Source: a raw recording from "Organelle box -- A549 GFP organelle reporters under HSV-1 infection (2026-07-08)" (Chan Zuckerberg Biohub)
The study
Live A549 human lung adenocarcinoma cells, each well carrying one GFP-tagged organelle marker, are left uninfected or given mCherry-tagged herpes simplex virus 1 (HSV-1) at MOI 3 and imaged on a spinning-disk confocal. Here the marker is TOMM70 (mitochondrial outer membrane).

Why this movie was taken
It is one field of well B3, an infected well, among 32 infected fields (wells B3, C3) and 18 uninfected ones (A3, D3) filmed with this marker. It was not chosen for what it shows. Top left: GFP-TOMM70, a maximum projection that may not span the whole cell depth. Top right: label-free phase, one plane. Bottom left: the virus's mCherry, which fills infected cells, one plane. Bottom right: Hoechst (DNA), one plane. Seven frames, at 0, 3, 6, 9, 12, 15 and 18 h after virus was added; 0.351 µm per pixel. Cells can move, divide or detach unseen between frames. Fluorescence is reduced in size and shown with gamma 0.7 and fixed contrast; the brightest parts can saturate. Bleaching, drift and focus are not corrected. Fields of one well may overlap and are not independent replicates.

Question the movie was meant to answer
What, if anything, happens to the mitochondrial marker, cell shape, viral mCherry and nuclear DNA stain over 18 h after virus is added, compared with uninfected wells?

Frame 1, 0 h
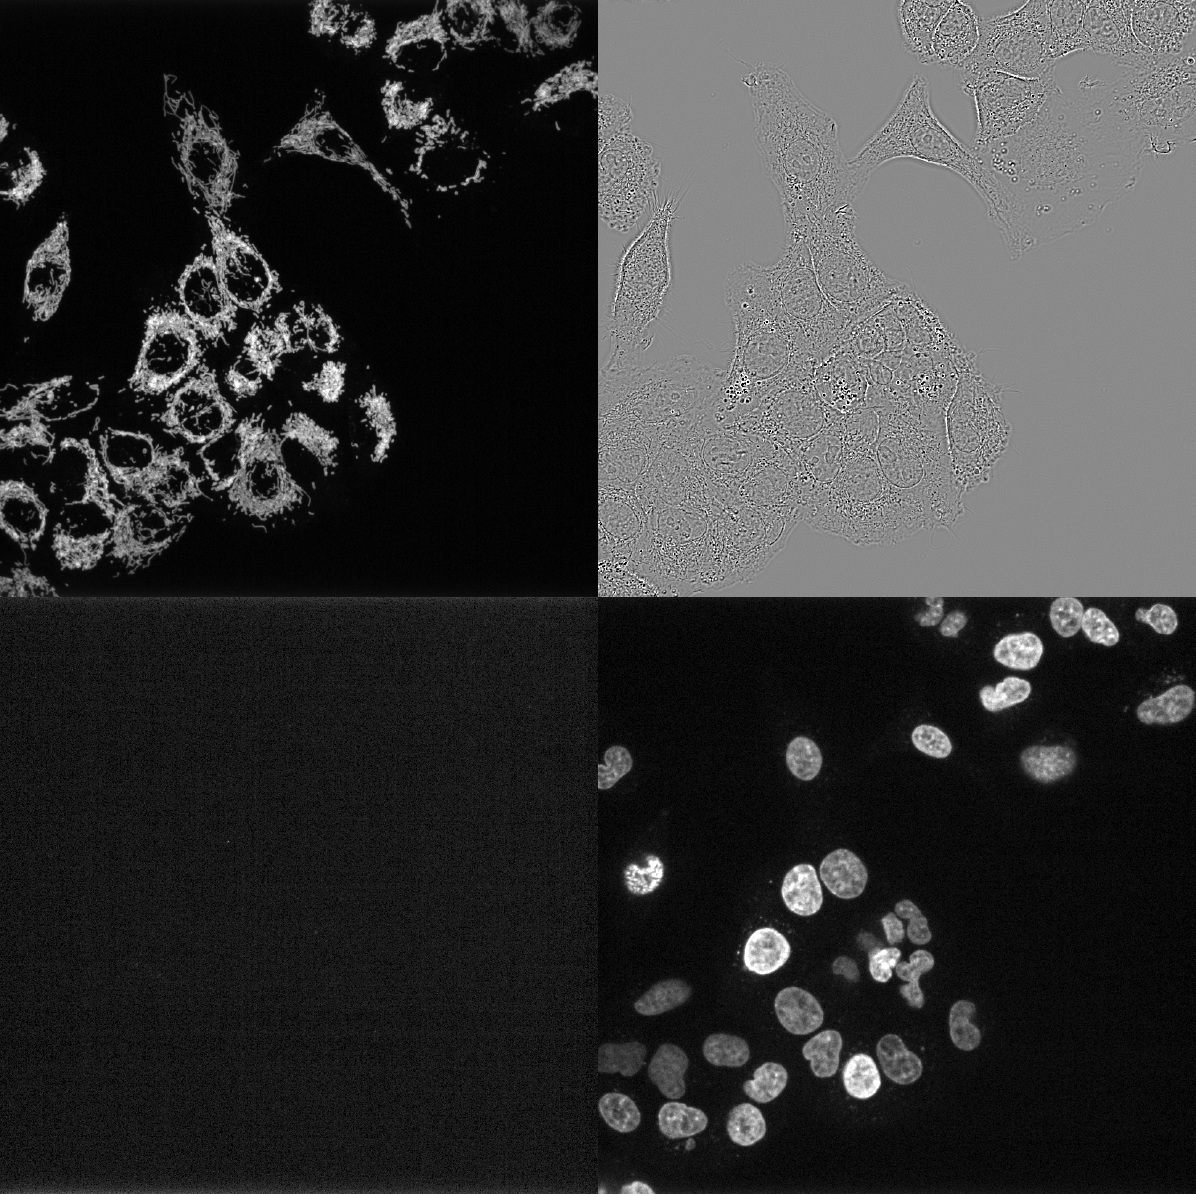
These A549 cells are growing as loose epithelial islands with bare substrate between them, and they have not yet begun to express the virus's reporter. GFP-TOMM70, an import receptor in the mitochondrial outer membrane, outlines mitochondria that cells constantly fuse, divide and move along microtubules. Here the network varies from cell to cell: the spread, elongated cells at the island's tip carry long filaments reaching into their processes, while crowded cells hold denser mitochondria around the nucleus, where projection makes individual tubules harder to separate.

Most nuclei are in interphase, with textured Hoechst-stained chromatin, though size and brightness differ, probably partly through DNA content and focus. One spindle-shaped cell beside the island has condensed, thread-like chromatin while still elongated, so it is probably in prophase. Several cells within the island already have lobed or fragmented-looking nuclei, and some are vacuolated; such features cannot later be credited to HSV-1 by default.

The virus must enter, deliver its genome to the nucleus and drive transcription before mCherry can accumulate, so the absence of cell-shaped mCherry is expected and does not show which cells have been entered. The experiment now asks whether infection reshapes mitochondria, chromatin and adhesion; uninfected wells must supply the comparison.

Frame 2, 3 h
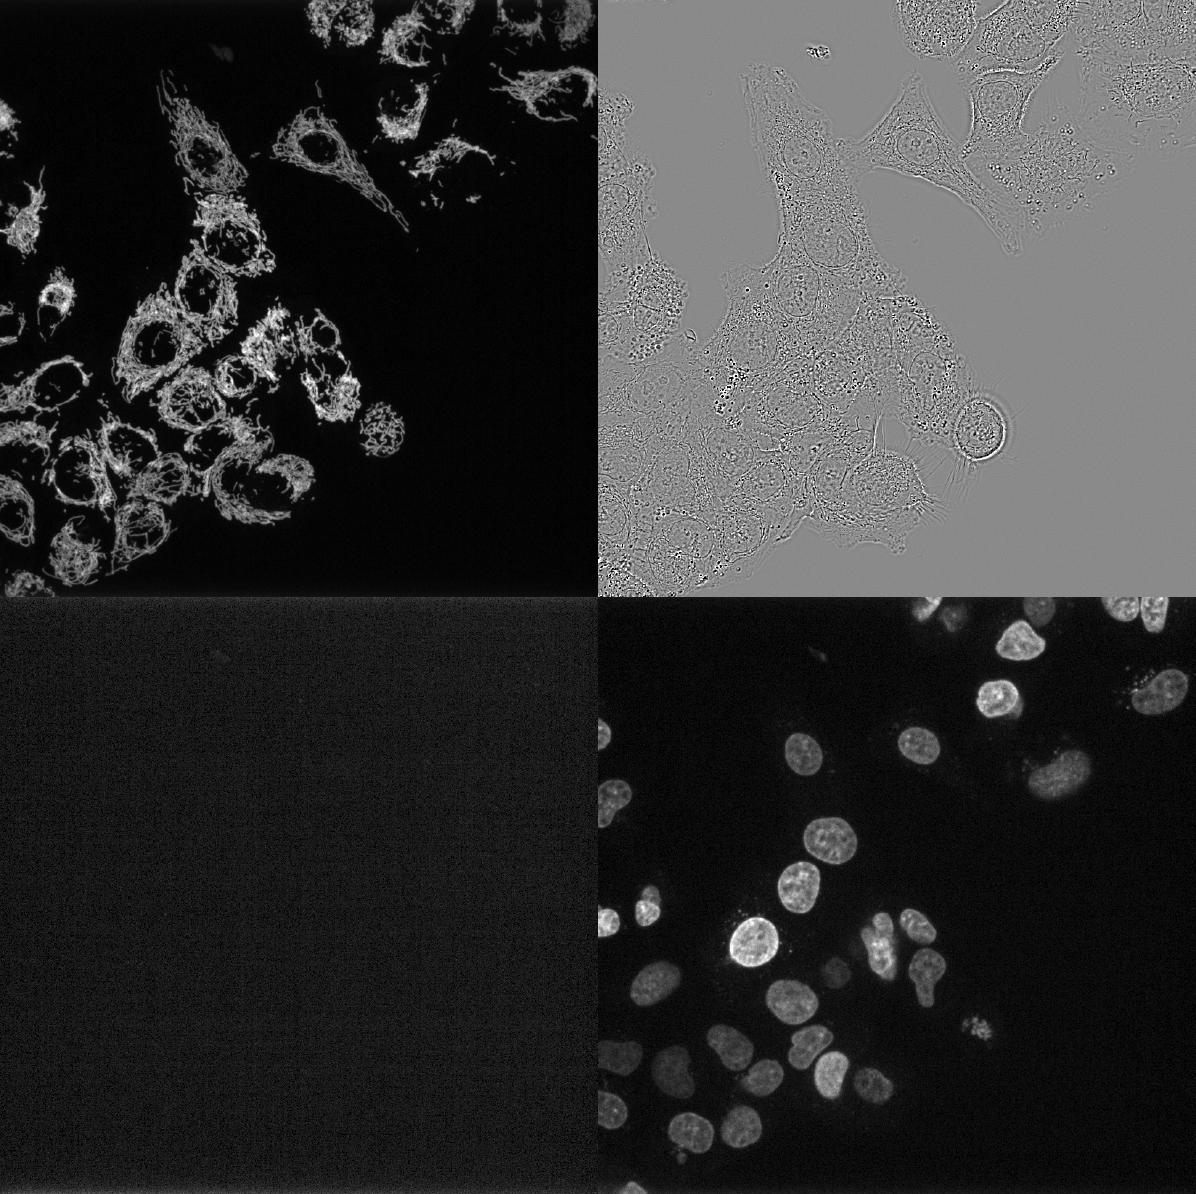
Cells in the island are remodelling while some still enter mitosis, with no detectable viral reporter at 3 h. At its outer margin, the cell that had an indented interphase nucleus and one-sided mitochondria has rounded into a smooth sphere. Its chromatin is condensed into separate clumps and its mitochondria are spread through the cytoplasm, which fits prometaphase better than apoptosis. The former prophase cell is gone; two small, compact nuclei near its position are probably its daughters, though division was not seen.

In many cells GFP-TOMM70 now resolves longer, more separate filaments, where several had dense or granular mitochondria at 0 h. This may reflect net fusion or stretching along microtubules as cells settle, but a focus shift could also sharpen tubules. A cell at the lower margin has drawn in its edge, leaving thin fibres on the substrate.

Absent mCherry does not exclude entry or early viral transcription, since fluorescent protein must be made and mature. None of these changes can yet be assigned to HSV-1.

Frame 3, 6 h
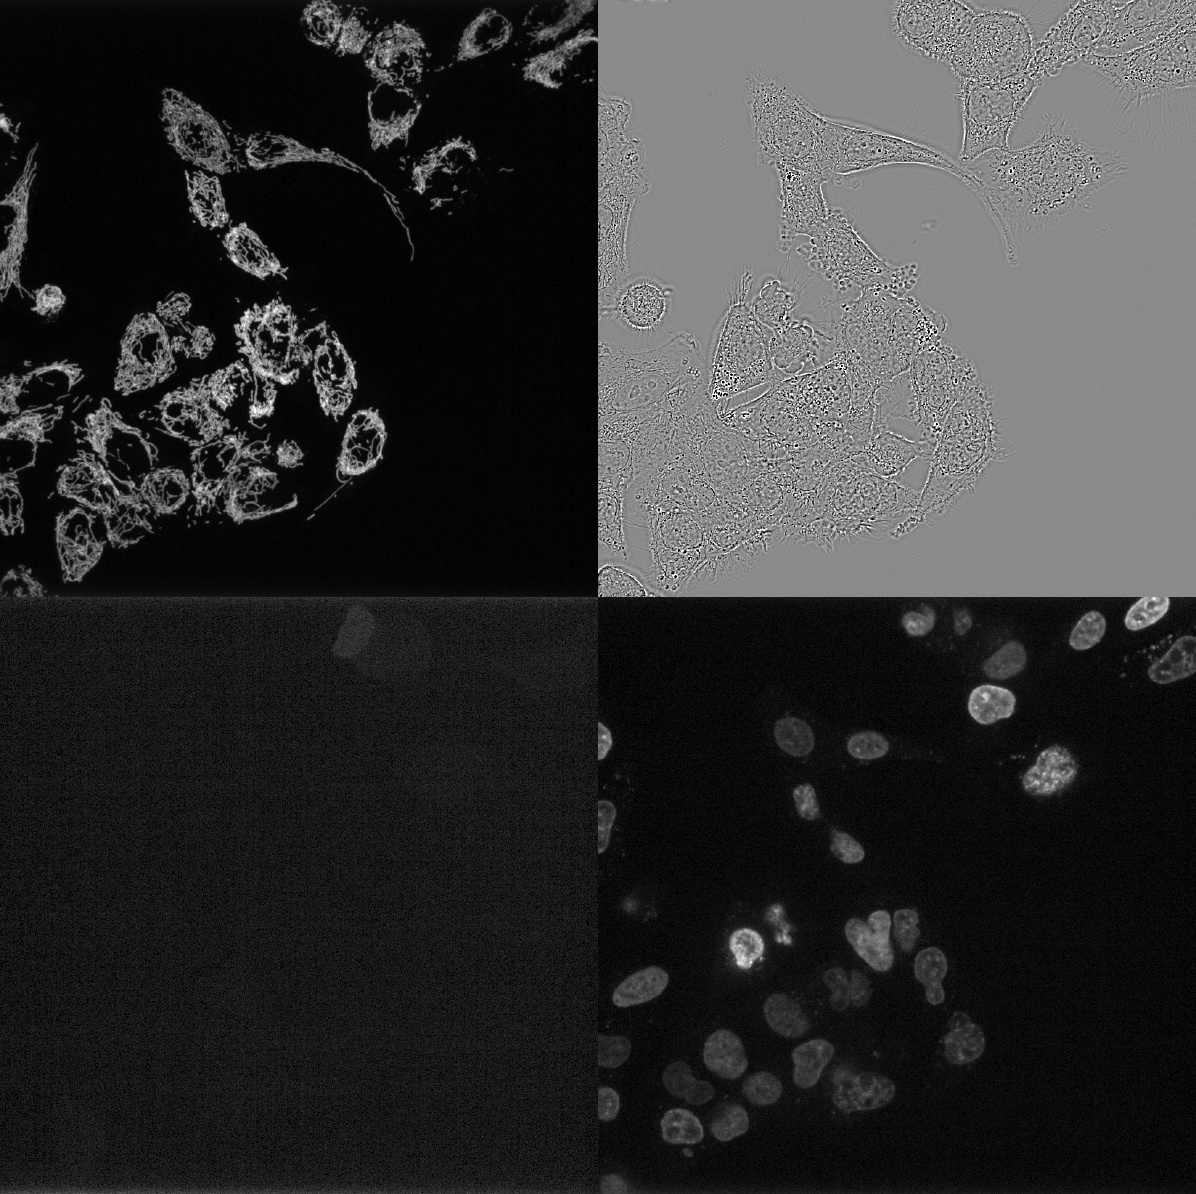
The first infected cells are now making detectable viral mCherry. In the upper cluster, one small cell is dimly filled and its larger neighbour is fainter still. Three more sites are barely above background: the far end of that cluster, the broad spread cell below it, and the lower end of the main island. Reporter onset therefore differs between cells. The larger neighbour keeps tubular mitochondria; the small cell's are too crowded to separate.

The island is losing its continuous sheet. Cells in its neck have narrowed, gaps have opened, and retraction fibres line several edges, suggesting actomyosin contraction against weakened adhesions. One large cell has drawn in around a smaller, more condensed nucleus; beside it, small rounded cell bodies contain broken-looking DNA, probably dying cells or fragments. These cells lack detectable mCherry, so early infection, unrelated death and ordinary movement all remain possible. The spindle cell's tail has thinned to a strand holding one mitochondrial filament.

The rounded mitotic cell is gone; a spread cell with an irregular nucleus lies nearby, perhaps a daughter or a mitotic-slippage product. The broad spread cell's chromatin has become coarse and bright, resembling prophase, but its faint mCherry makes viral chromatin remodelling possible. GFP-TOMM70 shows no general mitochondrial fragmentation.

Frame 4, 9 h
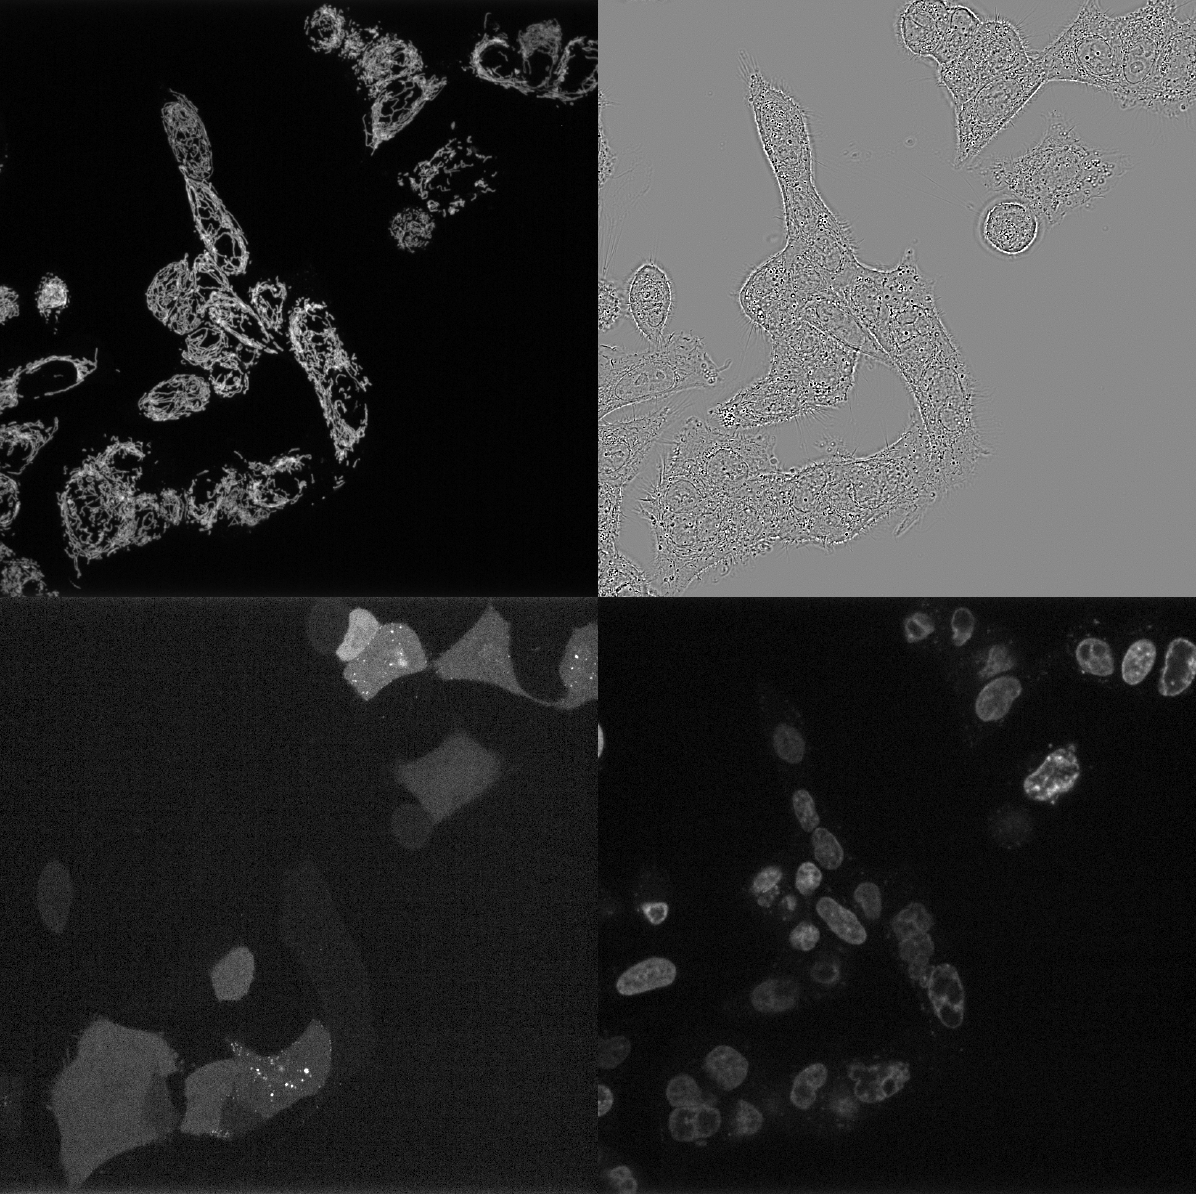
Infection has passed into widespread viral expression: mCherry now fills cells in the upper cluster, along the island's lower strip and more dimly elsewhere, while most central cells remain negative. Some positive cells also hold bright puncta, perhaps mCherry concentrated in lysosomes or aggregates.

At lower left, even mCherry spans several nuclei without clear internal borders, and their mitochondria form one crowded mass. This suggests cell fusion, though tightly packed cells reaching similar expression could look alike.

Several nuclei in positive cells have dark interiors edged by clumped chromatin, as when HSV-1 replication compartments displace host DNA. The coarse-chromatin cell, barely positive at 6 h, has stayed spread and is now clearly positive, making viral remodelling more likely than prophase.

Its sparse mitochondria are short and separate, but some already were at 0 h; negative central cells keep long filaments and other positive cells still have tubules, so fragmentation is not general.

A smooth, faintly positive sphere now sits beside that cell, where the spindle cell's tail was anchored. The spindle cell is gone, so it probably retracted onto this anchor and rounded. The island has opened around a central gap, but negative cells have moved too, so infection alone need not explain this.

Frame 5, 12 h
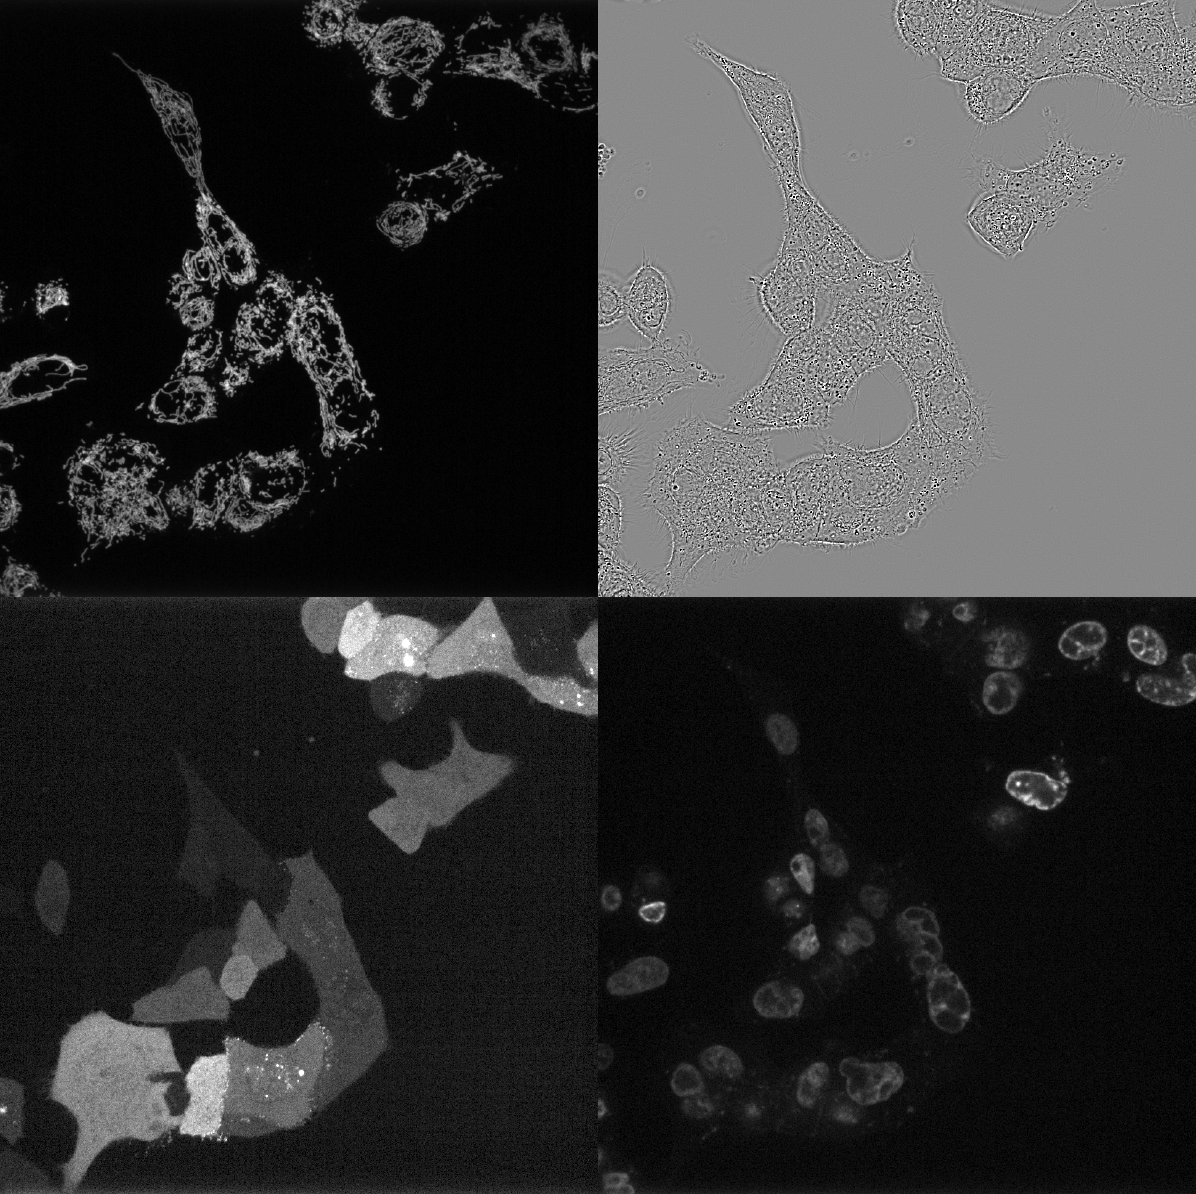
Viral expression is both strengthening in individual cells and spreading through the island. mCherry has brightened in the upper cluster and lower strip, the right-hand arm has gone from barely detectable to clearly positive, and several central cells now show it; the tip cell remains negative. This could reflect slower expression after the original exposure or secondary infection.

Nuclear remodelling has advanced: the cell once resembling prophase now has a bright chromatin rim around a darker interior, and nuclei in the arm look similar. This fits viral replication compartments pushing host DNA outward, although those compartments are not labelled.

Mitochondria in the lower-left mass and several central cells are shorter and more scattered, while the tip cell keeps long filaments. Yet a brightly positive upper cell retains tubules, so reporter level does not predict fragmentation.

Even mCherry across several nuclei still suggests fusion at lower left and in the arm, but sharp intensity steps along the strip show that not all neighbours share cytoplasm. Most cells remain attached.

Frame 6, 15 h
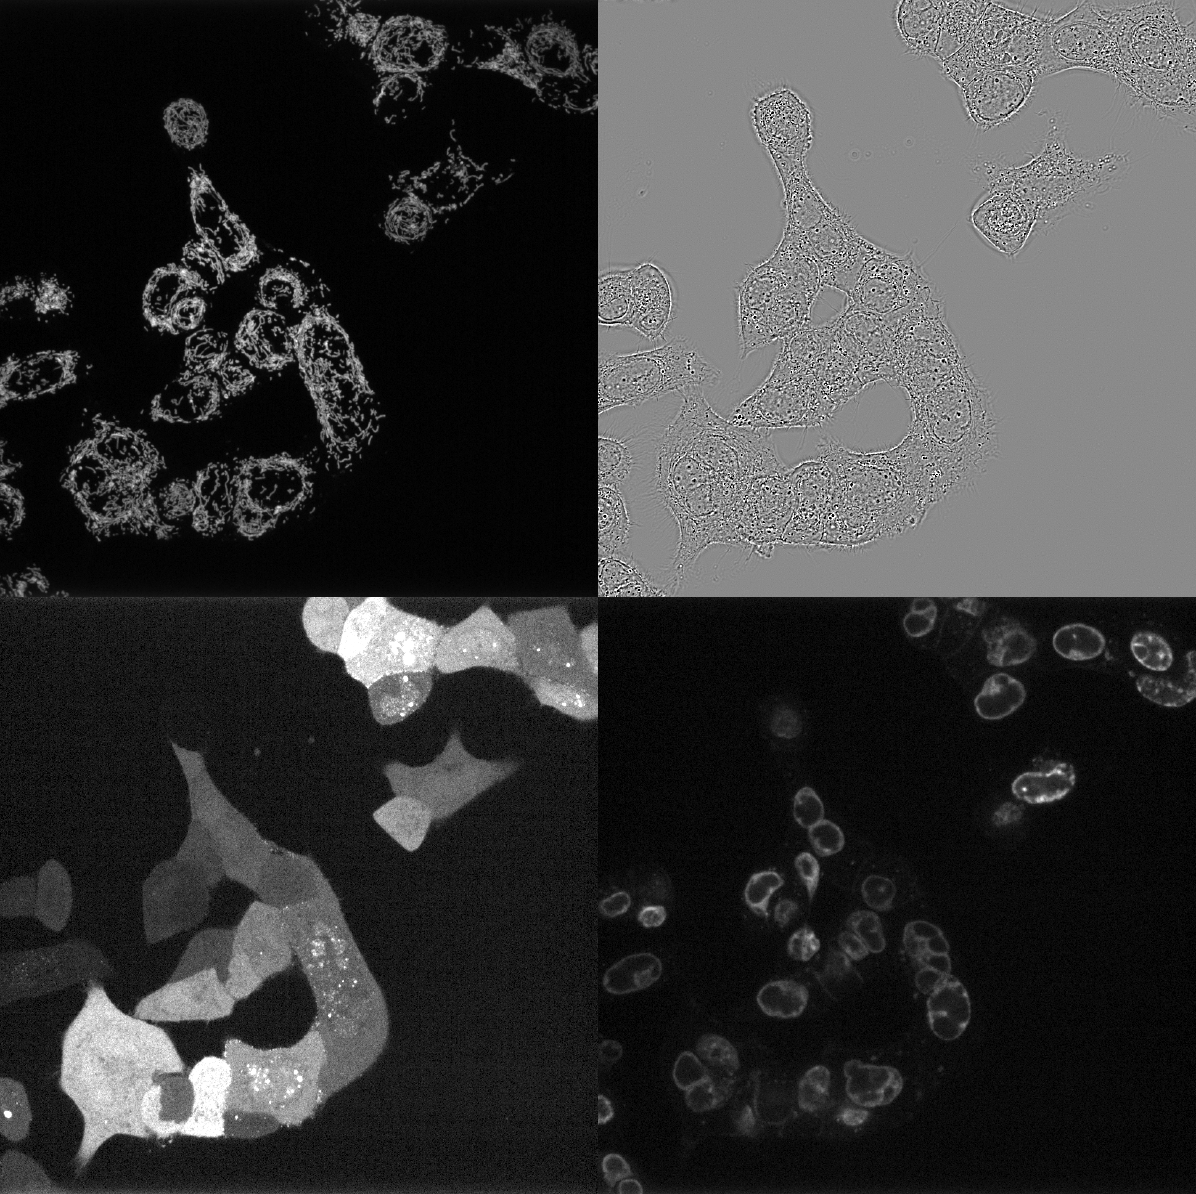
Viral expression has now strengthened in the island's neck, where cells that were barely positive at 12 h have reached the level of the arm. Their nuclei have changed with it, from textured chromatin to thin bright rims around dark interiors, so the remodelling seen first in early expressers is recurring in later ones, as expected if replication compartments enlarge. The match between neck and arm could reflect newly shared cytoplasm or converging expression. In the isolated pair, cells matched at 12 h now differ nearly twofold, so equal levels alone do not prove fusion.

A cell to the left of the main island gives the clearest mitochondrial change. At 12 h it had long cables, textured chromatin and no detectable mCherry; now its mitochondria are short pieces, its chromatin forms a rim and mCherry is just appearing. Elsewhere, rings of mitochondria around nuclei look clearer in the lower-left mass and several central cells. HSV-1 can gather mitochondria beside the nucleus [PMC7948757], but uninfected A549 cells here also have such rings. Filaments persist in the arm.

mCherry puncta have multiplied over or beside the arm's nuclei, from roughly 20 to 70, still of unknown identity.

The tip cell has retracted its tail and rounded without detectable mCherry; mitosis, detachment or early infection are all possible.

